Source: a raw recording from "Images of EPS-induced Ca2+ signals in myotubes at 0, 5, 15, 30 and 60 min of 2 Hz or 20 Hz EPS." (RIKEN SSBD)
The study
Differentiated mouse C2C12 myotubes (cultured skeletal muscle cells) were given low-frequency (2 Hz) or high-frequency (20 Hz) electrical pulse stimulation (EPS) for up to 60 min, as a culture model of muscle contraction, and imaged for calcium at set time points.

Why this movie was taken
It is the 2 Hz, nominal 30 min clip. Four clips are available, each of a different field: 2 Hz at 0, 5 and 30 min, and 20 Hz at 0 min. Grey is a calcium indicator (name unknown, GFP filter); a cell brightening reports rising intracellular calcium, but differences between cells may also reflect indicator amount and thickness. Single panel, 10x, widefield (inferred), 1.29 µm per pixel, field 867 x 660 µm. 46 frames, 0.641 s apart, 50 ms exposure, 0 to 28.8 s of clip time. EPS is inferred to be on throughout, so there is no unstimulated baseline; pulse voltage and width are unknown. The camera (1.56 frames/s) is slower than the pulses: pulse-locked signals would alias to an apparent repeat of about 2.3 s (3-4 frames), and single transients and twitches are not resolved. Contrast is fixed (gamma 0.8), without bleach correction; brightness is not comparable between movies.

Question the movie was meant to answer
At the 30 min time point of 2 Hz EPS, does the calcium signal in the myotubes change during the clip, and if so where, when and in which cells?

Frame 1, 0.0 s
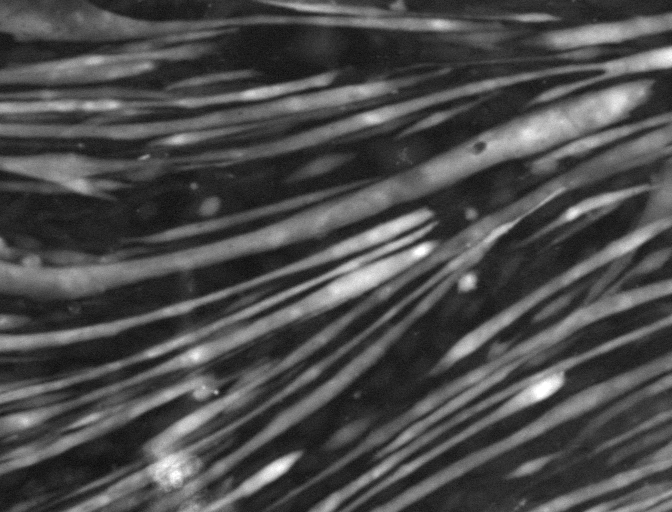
C2C12 myoblasts have fused here into long, roughly parallel myotubes, each a shared cytoplasm with many nuclei, while short spindle-shaped cells between them are probably unfused myoblasts or small myotubes, and the few rounded, granular bodies are probably dying cells or debris. In skeletal muscle generally, a depolarising pulse is sensed by Cav1.1 in the surface membrane and T-tubules, which opens RyR1 on the sarcoplasmic reticulum. The released calcium binds troponin C and permits crossbridge cycling, then SERCA pumps it back within a fraction of a second. At 2 Hz a mature fibre has time to recover between pulses. Cultured myotubes, with immature T-tubules and stores, may clear calcium more slowly or fail to follow every pulse.

The clip asks whether, around 30 minutes into pacing, myotubes still cycle calcium, hold it raised, or have fallen silent. In this first frame every myotube carries some indicator signal, brighter in a few cells and in blunt, swollen ends. That pattern cannot yet be read as calcium, because thicker cytoplasm and greater dye loading would give the same result, and the brighter spots along the tubes may be nuclei. The myotubes look extended and intact, with no widespread hypercontraction; whether they are responding needs later frames.

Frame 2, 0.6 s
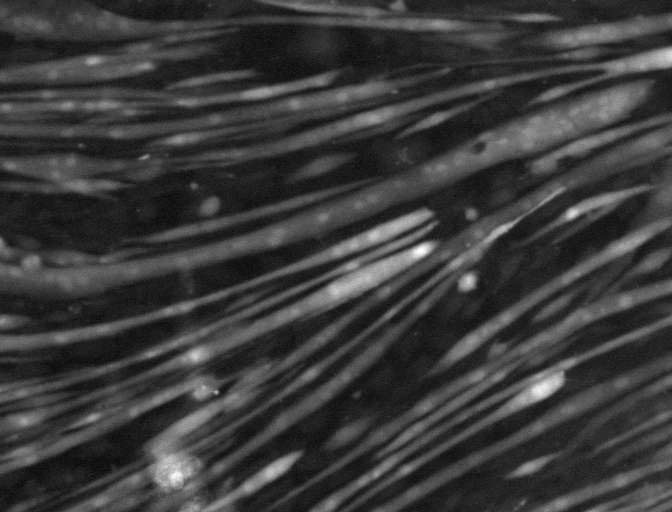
Many myotubes drop their cytoplasmic calcium together within this 0.64 s, so after about 30 minutes of pacing they still release and clear it. The broad myotube falls most, along nearly its whole length, and many neighbours dim with it. Rounded bodies and several thin spindle-shaped cells hardly change, which argues against an illumination change or bleaching. So part of the signal in the first frame, at least in the broad tube, was raised calcium.

Shared timing fits a common electrical pulse, with SERCA probably returning calcium to the sarcoplasmic reticulum. If tubes follow every pulse, this frame falls only about 0.14 s later in the cycle, but two samples cannot show that. As the cytoplasm dims, rows of rounded spots emerge, probably nuclei, where calcium may fall later or dye sits at higher level. The tube ends and the broad tube's vacuole-like gap stay put, so there is no net shortening between these samples; a twitch could be missed.

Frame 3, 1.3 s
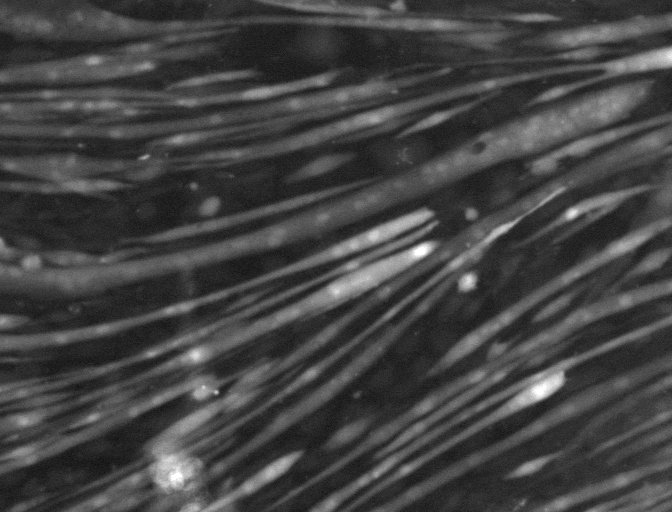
Calcium in the myotubes keeps falling, but far more slowly than in the previous interval, and cytoplasm and rounded spots now fall together. In the broad tube the cytoplasm loses about a tenth of its remaining signal and the spots along it lose a similar share. The spots look less distinct mainly because a haze over the whole field has risen. If they are nuclei, they are therefore not emptying late at this stage: the nuclear interior has no SERCA, so its calcium probably leaves through the pores, but any lag behind the cytoplasm may already be over by now. The bright spots in some narrower tubes also persist, which could reflect more dye or thickness.

At least one pulse should fall in each 0.64 s interval, yet no tube is visibly raised again. Either these tubes skipped recent pulses and are relaxing slowly, or they follow every pulse and the camera is catching progressively later phases, now about 0.28 s past the first. A rise in the next frames would not by itself separate the two. Tube ends and the broad tube's gap stay put, so no shortening is captured.

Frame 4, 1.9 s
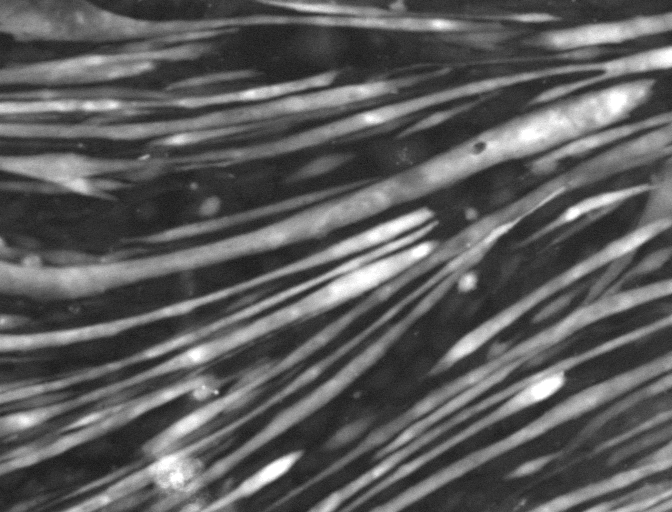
The myotubes release calcium again, nearly all within one 0.64 s interval, so after about 30 minutes of pacing their stores still refill enough for another transient. Tubes of every width brighten along their visible length, while rounded bodies and several spindle cells barely change. Shared timing points to the electrical pulse as trigger, probably opening RyR1.

In the broad tube the signal slightly more than doubles, by about the same factor at its free end, its middle and its far end. The free end looks strongest because it was already brighter, probably from thicker cytoplasm or more dye, so nothing here shows that release or store content differs along the tube. The spots blend into the cytoplasm, as expected if nuclei follow cytoplasmic calcium late or rise less.

This sample falls about 0.42 s into the cycle relative to the first frame, so pulse-by-pulse following remains possible, as do skipped pulses. The broad tube's gap and the tube ends stay put. The fan-shaped tube near the left edge seems to change outline only because its cytoplasm brightens past an overlapping neighbour that does not respond; its own edges hold position, so this is not a twitch.

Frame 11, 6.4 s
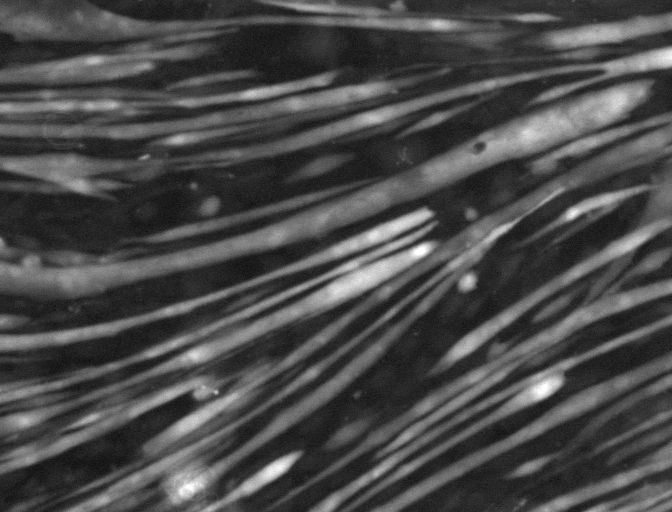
The myotubes are still cycling calcium together, releasing and clearing it repeatedly, so at this time point they have neither fallen silent nor fused their responses into a plateau; without an unstimulated baseline, a raised floor between releases cannot be excluded. Another shared release is caught at 3.8 s and is still high at 4.5 s. The tubes then dim over two samples, the nuclear spots standing out as the cytoplasm clears, and refill with calcium together by 6.4 s. Fall, slower fall and abrupt rise follow the same order as before, which favours a regular response over irregular skipping.

Three repeats in 6.4 s give about 2.1 s each, a little shorter than the expected alias. A mismatch of 1-2% between camera and pulse clocks would explain this if the tubes follow every pulse, and this frame would then fall about 0.05 s later in the response than the 1.9 s one. The broad tube is about a quarter dimmer than at 1.9 s along its whole length. Cells that do not respond have dimmed by about a tenth, and a later point on the decay could account for the rest, so fatigue is not shown.

The broad tube's gap and the blunt tube ends hold position, so there is no sustained shortening. The granular body low in the field has drifted roughly 30 µm since the start while staying bright, consistent with a loosely attached dying cell or debris.

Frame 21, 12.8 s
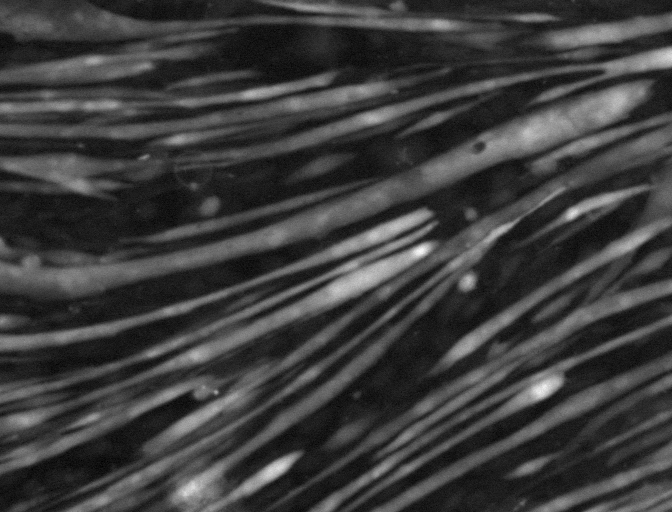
After another 6.4 s of pacing, the myotubes still empty and refill their cytoplasm with calcium together, so the response has neither run down nor fused into a sustained rise. Shared releases are caught at 8.3 and 10.3 s. Before this frame the tubes dim over several samples, leaving probable nuclei visible in the broad tube. They then brighten across the field within one 0.64 s sample. Stores therefore probably still reload between releases, most likely through SERCA.

The sequence of bright and dim samples has now repeated almost exactly every ten frames: 0, 6.4 and 12.8 s look alike, as do 1.9 and 8.3 s. Three releases per 6.4 s make the apparent repeat 2.14 s. That is what a response to every pulse would give if the camera and pulse clocks differ by about 1.4%; at exactly nominal rates this bright sample would sit beside the dim 1.3 s one, which fits poorly.

The broad tube is about an eighth dimmer than at 6.4 s, but a rounded body that does not respond has dimmed by the same fraction, so this is an optical loss or bleaching and not evidence of fatigue. Tube ends and the broad tube's gap hold position, showing no lasting shortening.

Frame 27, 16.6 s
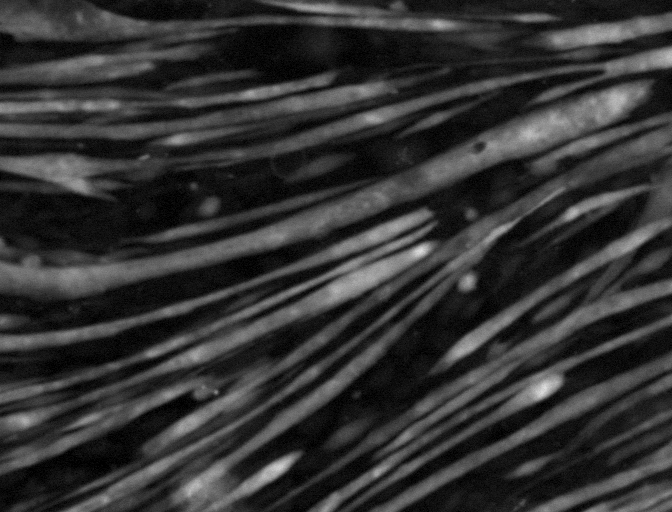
After nearly four more seconds of pacing, the myotubes are still releasing and clearing calcium together, with no visible run-down, sustained rise or lasting shortening. The broad tube is about as bright as at 12.8 s, and its gap and blunt ends stay put. Within the final cycle, most of the fall takes one 0.64 s sample, a smaller loss follows, and the whole rise fits in the next sample; spindle cells and a rounded body change far less.

Several bright spots and swollen ends are now less prominent than at 12.8 s, although the tube cytoplasm is similarly raised. On the repeat seen so far, this sample falls about 0.1 s sooner after a release than the 12.8 s one if tubes follow every pulse. It therefore probably caught the cytoplasm raised before calcium had filled the nuclei, which supports a nuclear lag.

The bright samples keep their order of three, three, then four frames, so release remains regular. A response to every fourth pulse would repeat every 2.0 s, about 6% faster than seen, whereas pulse-by-pulse following needs a clock mismatch of only 1-2%.

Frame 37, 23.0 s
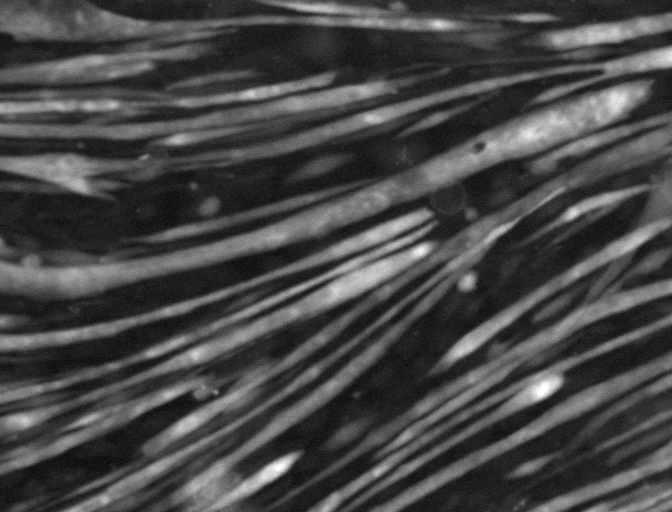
The myotubes still empty and refill their cytoplasm with calcium together, with no run-down after another 6.4 s of pacing. Most of the fall takes one 0.64 s sample, a smaller loss follows, and release returns within the next, while the rounded body below the tubes changes little. The broad tube is about a quarter brighter than at 16.6 s and patchy toward its free end. Cells that do not respond have brightened by nearly a fifth, so most of that gain is optical and a larger release is not established. Its gap and the blunt tube ends hold position.

Timing still favours pulse-by-pulse following over a response to every fourth pulse. A combined clock mismatch of about 1.5% lines up all the bright and dim samples so far, whereas a fixed fourth-pulse response would need about 6%. No expected bright sample has been missing, which argues against frequent or irregular skipping, although most pulses are not sampled near their peak.

A faint thin-walled sphere now beside the broad tube has drifted roughly 200 µm since 16.6 s, crossing that tube, so it is probably floating debris or a detached cell remnant carried by the medium.

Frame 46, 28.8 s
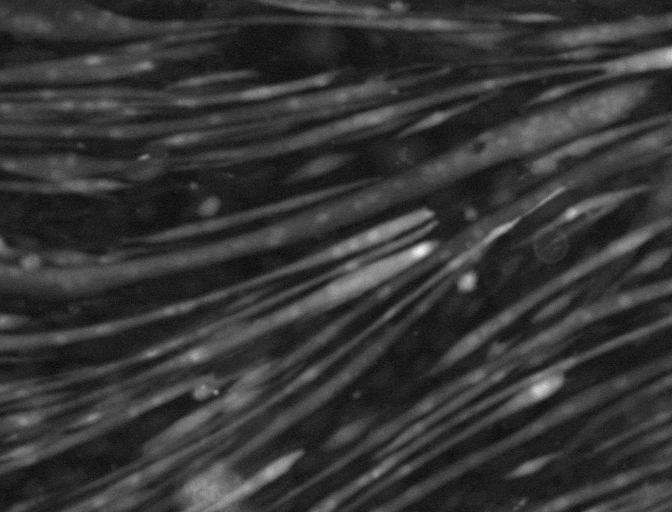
The myotubes clear calcium from their cytoplasm as the clip ends, completing another shared release and recovery. They release across the field between 26.9 and 27.5 s, lose most of the rise by 28.2 s and a little more by 28.8 s, as SERCA probably refills the stores. The broad tube returns close to its 26.9 s level, so calcium is not visibly accumulating between releases. Its probable nuclei blur into the raised cytoplasm at 27.5 s and stand out again as it clears, fitting the proposed nuclear lag. One narrow tube's tip stays bright, perhaps from slower clearance, dye or thickness.

The rises at 1.9 and 27.5 s fit twelve repeats averaging 2.1 s, close to the expected alias, so pulse-by-pulse following remains favoured though unproven. Near 30 minutes of pacing, therefore, most myotubes keep cycling calcium without clear run-down; the clip cannot measure each transient. Tube ends and the broad tube's gap show no lasting shortening. The thin-walled sphere has drifted roughly 150 µm, confirming that it floats free.

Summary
After about 30 minutes of 2 Hz pacing, these fused, multinucleate C2C12 myotubes still cycle calcium together. In skeletal muscle, a depolarising pulse acts through Cav1.1 to open RyR1, and SERCA then returns the released calcium to the sarcoplasmic reticulum. Here the cytoplasm clears mostly in one 0.64 s sample (0 to 0.6 s), more slowly by 1.3 s, and fills again by 1.9 s. Shared releases then recur at about 3.8, 6.4, 8.3, 10.3, 12.8, 14.7 and 16.7 s, and onward to 27.6 s, in a regular order of three, three, then four frames. The average repeat is about 2.13 s, as expected if the camera slowly samples a response to every pulse, with a timing mismatch of about 1.5%. Laid over one another at that repeat, all samples form one transient. If it lasts one 0.5 s pulse interval, calcium rises within about 0.03 s and loses half its rise in about 0.1 s. Regular skipping remains possible, but a response to every fourth pulse would need a 6% clock error. The cytoplasm clears again by 28.8 s, with no progressive accumulation or lasting shortening visible.

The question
Yes, calcium changes throughout the clip, and the movie answers this partly. Most myotubes, broad and narrow, rise and fall together along their visible length. The broad tube shows it best: raised at 0, 1.9, 6.4, 12.8, 16.6, 23.0 and 27.5 s, cleared at 1.3, 15.4, 22.4 and 28.8 s, by about the same factor all along it. Several spindle cells and rounded bodies hardly respond. Measured against them, the peaks at matching points of the cycle stay within about a tenth and the troughs within a few percent, so there is no clear run-down or sustained rise. The apparent 2.1 s repeat is probably not the true calcium rhythm. In the companion 2 Hz, 0 min clip, myotubes are quiet at first and take up the same 2.1 s repeat after stimulation begins, which supports pulses as the cause. There the troughs stay two to three times above the quiet level. This clip has no baseline, so its myotubes may also rest on a raised floor. It cannot measure each transient singly.

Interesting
1. Probable nuclei stand out as the cytoplasm clears (1.3, 28.8 s) and blend in when it is raised. At equal cytoplasmic signal they are about a tenth brighter on the decline than just after release, as if nuclear calcium lags by some hundredths of a second, and they rise less. This could link contraction to gene control. Confidence is moderate, since dye may behave differently in nuclei and out-of-focus cytoplasm contributes. Test with nuclear-targeted and cytoplasmic calcium sensors plus a DNA stain, imaged at 50 frames/s or faster.

2. Calcium roughly doubles in these tubes without visible contraction. Even in raised samples no part of the tubes shifts by more than about 1 µm, and the fan-shaped tube near the left edge only seems to change outline as it brightens past an unresponsive neighbour. C2C12 myotubes paced at 1 Hz elsewhere mostly contracted (PMC3534077), whereas human myotubes raised calcium without contracting (PMC4545874). Firm anchoring or immature sarcomeres may explain it. Confidence is moderate, because motion along a smooth tube is hard to see. Test with fast phase imaging, traction force measurement and alpha-actinin staining.

3. Several spindle cells hardly respond beside cycling myotubes, although one bright spindle-shaped cell low in the field does, so shape alone does not decide. The unresponsive ones may be unfused and lack Cav1.1–RyR1 coupling, or be too short to be depolarised by the field. In human cultures, an RyR1 activator raised calcium in myotubes but not in neighbouring mononuclear cells (PMC4545874). The weak response is fairly clear; the cause is a guess. Test with higher voltage, caffeine, then myosin heavy chain and RyR1 staining of the same cells.

